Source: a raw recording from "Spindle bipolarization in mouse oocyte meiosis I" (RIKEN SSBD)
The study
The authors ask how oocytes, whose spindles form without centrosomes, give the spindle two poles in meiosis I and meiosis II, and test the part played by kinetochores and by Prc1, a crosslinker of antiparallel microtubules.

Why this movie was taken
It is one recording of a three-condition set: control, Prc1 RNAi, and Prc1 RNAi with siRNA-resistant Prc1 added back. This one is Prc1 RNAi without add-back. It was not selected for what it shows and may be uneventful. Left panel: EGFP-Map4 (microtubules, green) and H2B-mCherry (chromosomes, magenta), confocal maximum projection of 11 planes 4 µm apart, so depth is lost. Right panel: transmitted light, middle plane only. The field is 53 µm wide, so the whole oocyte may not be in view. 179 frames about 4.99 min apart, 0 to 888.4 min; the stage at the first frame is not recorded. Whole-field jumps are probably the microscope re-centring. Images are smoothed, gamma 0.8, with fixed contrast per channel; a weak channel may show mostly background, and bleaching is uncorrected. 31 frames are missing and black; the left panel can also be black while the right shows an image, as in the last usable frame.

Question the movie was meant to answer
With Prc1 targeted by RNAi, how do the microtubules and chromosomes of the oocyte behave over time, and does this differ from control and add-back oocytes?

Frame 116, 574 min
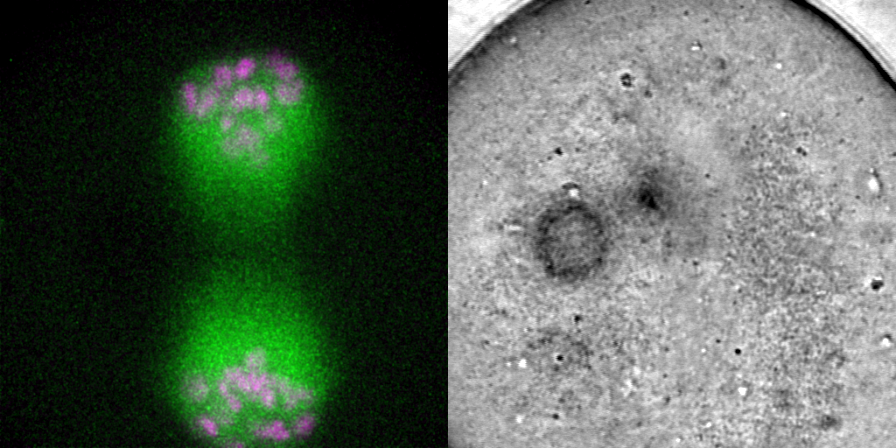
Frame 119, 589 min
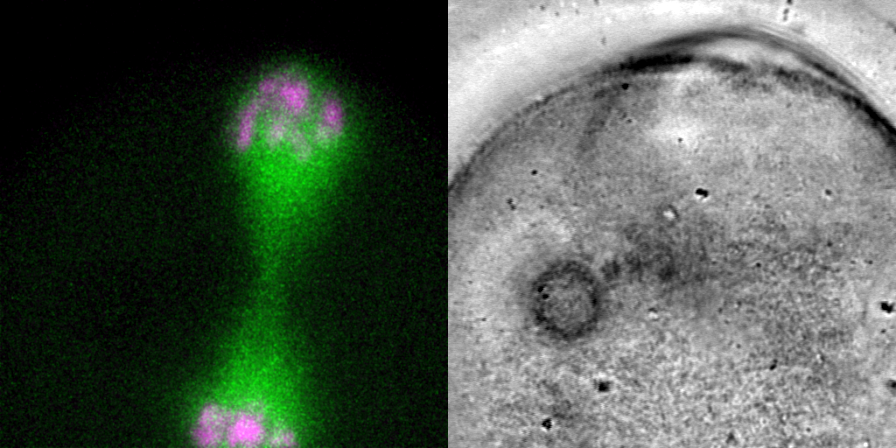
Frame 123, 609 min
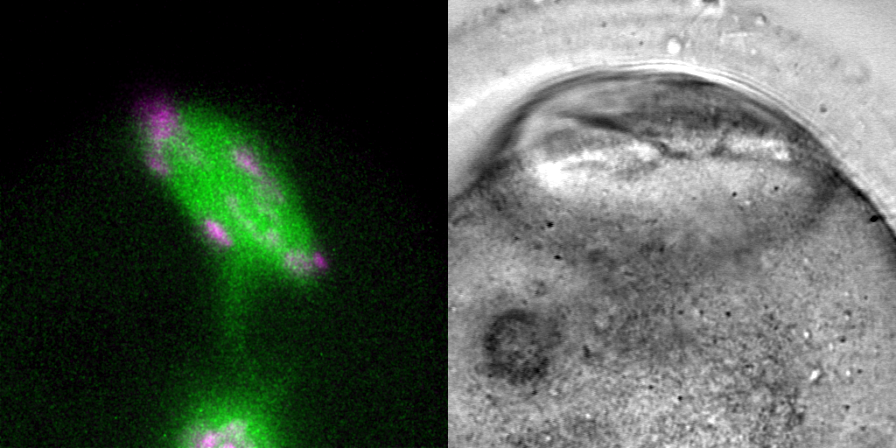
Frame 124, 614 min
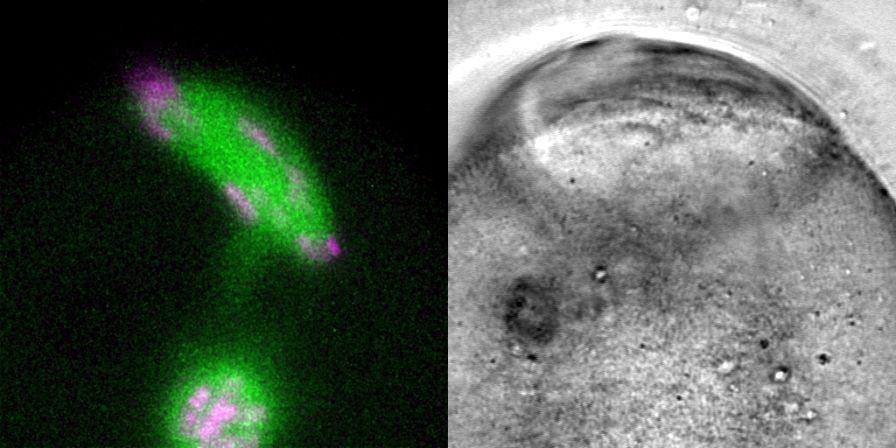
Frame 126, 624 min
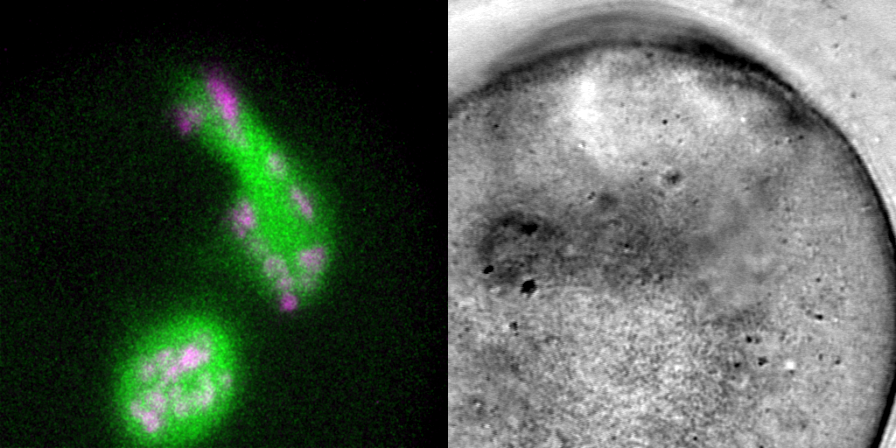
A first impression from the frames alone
A polar-body-like dome forms over the outer chromosomes, then flattens and leaves both sets in one cytoplasm. Frames show a lens-shaped dome by 609 min, a smoother inner boundary at 614 min, and by 624 min a continuous rounded cortex with the whole outer Map4 array beneath it. No closed boundary around the outer set was seen. The single control and add-back oocytes kept a closed polar body (from the notes). Known biology: Prc1 organises the midzone that supports cytokinesis. Inference: the furrow failed to seal and regressed, because the midzone was weak, because the waist lay deep below the deforming cortex, or both. A delayed anaphase or light damage could also contribute.

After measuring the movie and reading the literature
Polar body starts, fails and is reabsorbed
In the one Prc1-depleted mouse egg filmed here, the surface bulged over one chromosome set as if to bud off a polar body, but within about 50 minutes the bulge flattened and both sets came together in one cell, a division failure that the source paper already reports.

When a mouse oocyte finishes its first meiotic division, it pushes half of its chromosomes into a small polar body and pinches it off. In the one Prc1 RNAi oocyte available, this began and then failed. The cause cannot be tested here: no membrane, actin, myosin or Prc1 was imaged, and there is one oocyte per condition.

What is seen: the spindle splits at 569 min. A bulge over the outer chromosome set is present by 584 min, grows into a lens, is lower by 619-624 min and nearly gone by 634-639 min. The cell edge departs from a circle by 0.61-1.42 µm in 6 of 6 traced dome frames and by at most 0.39 µm in 33 of 33 traced frames from 130 to 168; later frames gave larger values that I attribute to bad tracing of a pale rim. The outer microtubule array then joins the inner one, and both chromosome sets share a single barrel. The control and the add-back oocyte each closed a polar body.

Could the display have made this? A projection could overlay two separate arrays, and the middle transmitted-light plane could miss a membrane. But it would not make the two arrays reshape into one barrel that stays single for about 200 minutes. Re-centring and missing frames shift or hide images; they do not merge arrays. By eye no sharp membrane lies under the dome, but a numerical edge test could not tell it from the closed polar bodies in the other movies, so a brief closure is not strictly excluded.

The best explanation is a weak central spindle. In the first 5-15 minutes after the split, the waist holds 0.22-0.23 of the half-spindle microtubule signal, against 0.66-0.80 in add-back and 0.49-0.76 in control. The sets also separate further, to 38.6 µm against 32.1 and 34.1 µm. Against this, from about 30 minutes the waist values overlap, as the normal waists narrow. The spindle also lay deep, and anaphase was about 90-100 minutes later than in the other two oocytes, so depth, delay or damage may contribute; the add-back, also rather central, still divided.

None of this is new as biology. The source paper, PMC7253481, states that Prc1-depleted oocytes 'failed to complete cytokinesis (Supplementary Fig. 7e)' and that resistant Prc1 rescued this; this file is named for that figure, which could not be viewed. Disrupting other midzone proteins gives related defects, and protrusion driven by post-anaphase spindle movement is known. What is left is the time course of one reabsorbed dome, an illustration of a published phenotype.

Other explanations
1. Deep or central spindle as main cause (15%) or contributor (about 40%). For: the control spindle end lay about 3 µm from the cortex at frame 91 by eye, in 2D, whereas here the spindle was central with the nearest upper cortex outside the field, and the apex-to-waist depth was about 27 µm at frame 118. Nampt loss gives deep furrowing. Against: the add-back spindle was also rather central and still closed a large polar body. Not separable with one oocyte per condition.
2. Late anaphase or light damage (about 7%). For: split at 569 min, against about 479 (control) and 469 min (add-back) from first frame. Against: the oocyte built a new bipolar-shaped spindle (a check and opening sheets); delay is a published effect of Prc1 RNAi. Stage at frame 1 is unrecorded.
3. A polar body that closed and then fused back (about 5%). For: a dark arc at 120-124, and the gradient measure does not exclude a boundary. Against: a faint Map4 bridge persists to 124-125 and flattening is gradual.
4. Polar body hidden out of plane, with overlap in projection only (under 3%). Against: the arrays reshape together into one barrel that stays single for about 200 min.

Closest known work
Nearest: PMC7253481 (opened, passages): the same experiment and the same result. Left as new: only the time course of a dome rising and being reabsorbed over about 50 min in one oocyte, which the unseen figure may already show.
PMC10979585 (opened, passages): blocking KIFC3 removes PRC1 from the oocyte midzone and impairs polar body extrusion; different target. It states that PRC1 was already known to be essential for midzone and cytokinesis in mouse oocytes.
PMC5268449 (opened, passages): Kif4 knockdown gives enlarged polar bodies; failure not complete.
PMC3878103 (opened, passages): the MKlp2 inhibitor paprotrain blocks polar body extrusion; described as MI arrest.
PMC7341875 (opened, passages): slow midzones give deep furrows and large fragments; division completes.
PMC6168559 (opened, passages): post-anaphase spindle movement drives protrusion.
PMC10602078 (opened, passages): PRC1 sits at the mouse oocyte midzone and midbody; no depletion in the passages read.

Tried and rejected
The first waist profile used the spindle's long axis and hit its search limit in control frames 97-100; it was replaced by the axis through the two chromosome sets, which gave the same result for the main and add-back movies and usable control values. The transmitted-light edge-sharpness test for a closed boundary failed to separate known closed polar bodies (control 3.2-7.2 at frames 105-115) from the dome, so it was dropped as evidence. Circle fits at 117, 125, 129 and 169-179 were rejected as bad traces. Map4 extent at one threshold mixes egg and polar body after division, and was not used. Absolute Map4 brightness was not compared, because contrast is set per movie. My earlier figure of 40 min for the dome was corrected to about 50 min. Searches found no paper closer than the source.

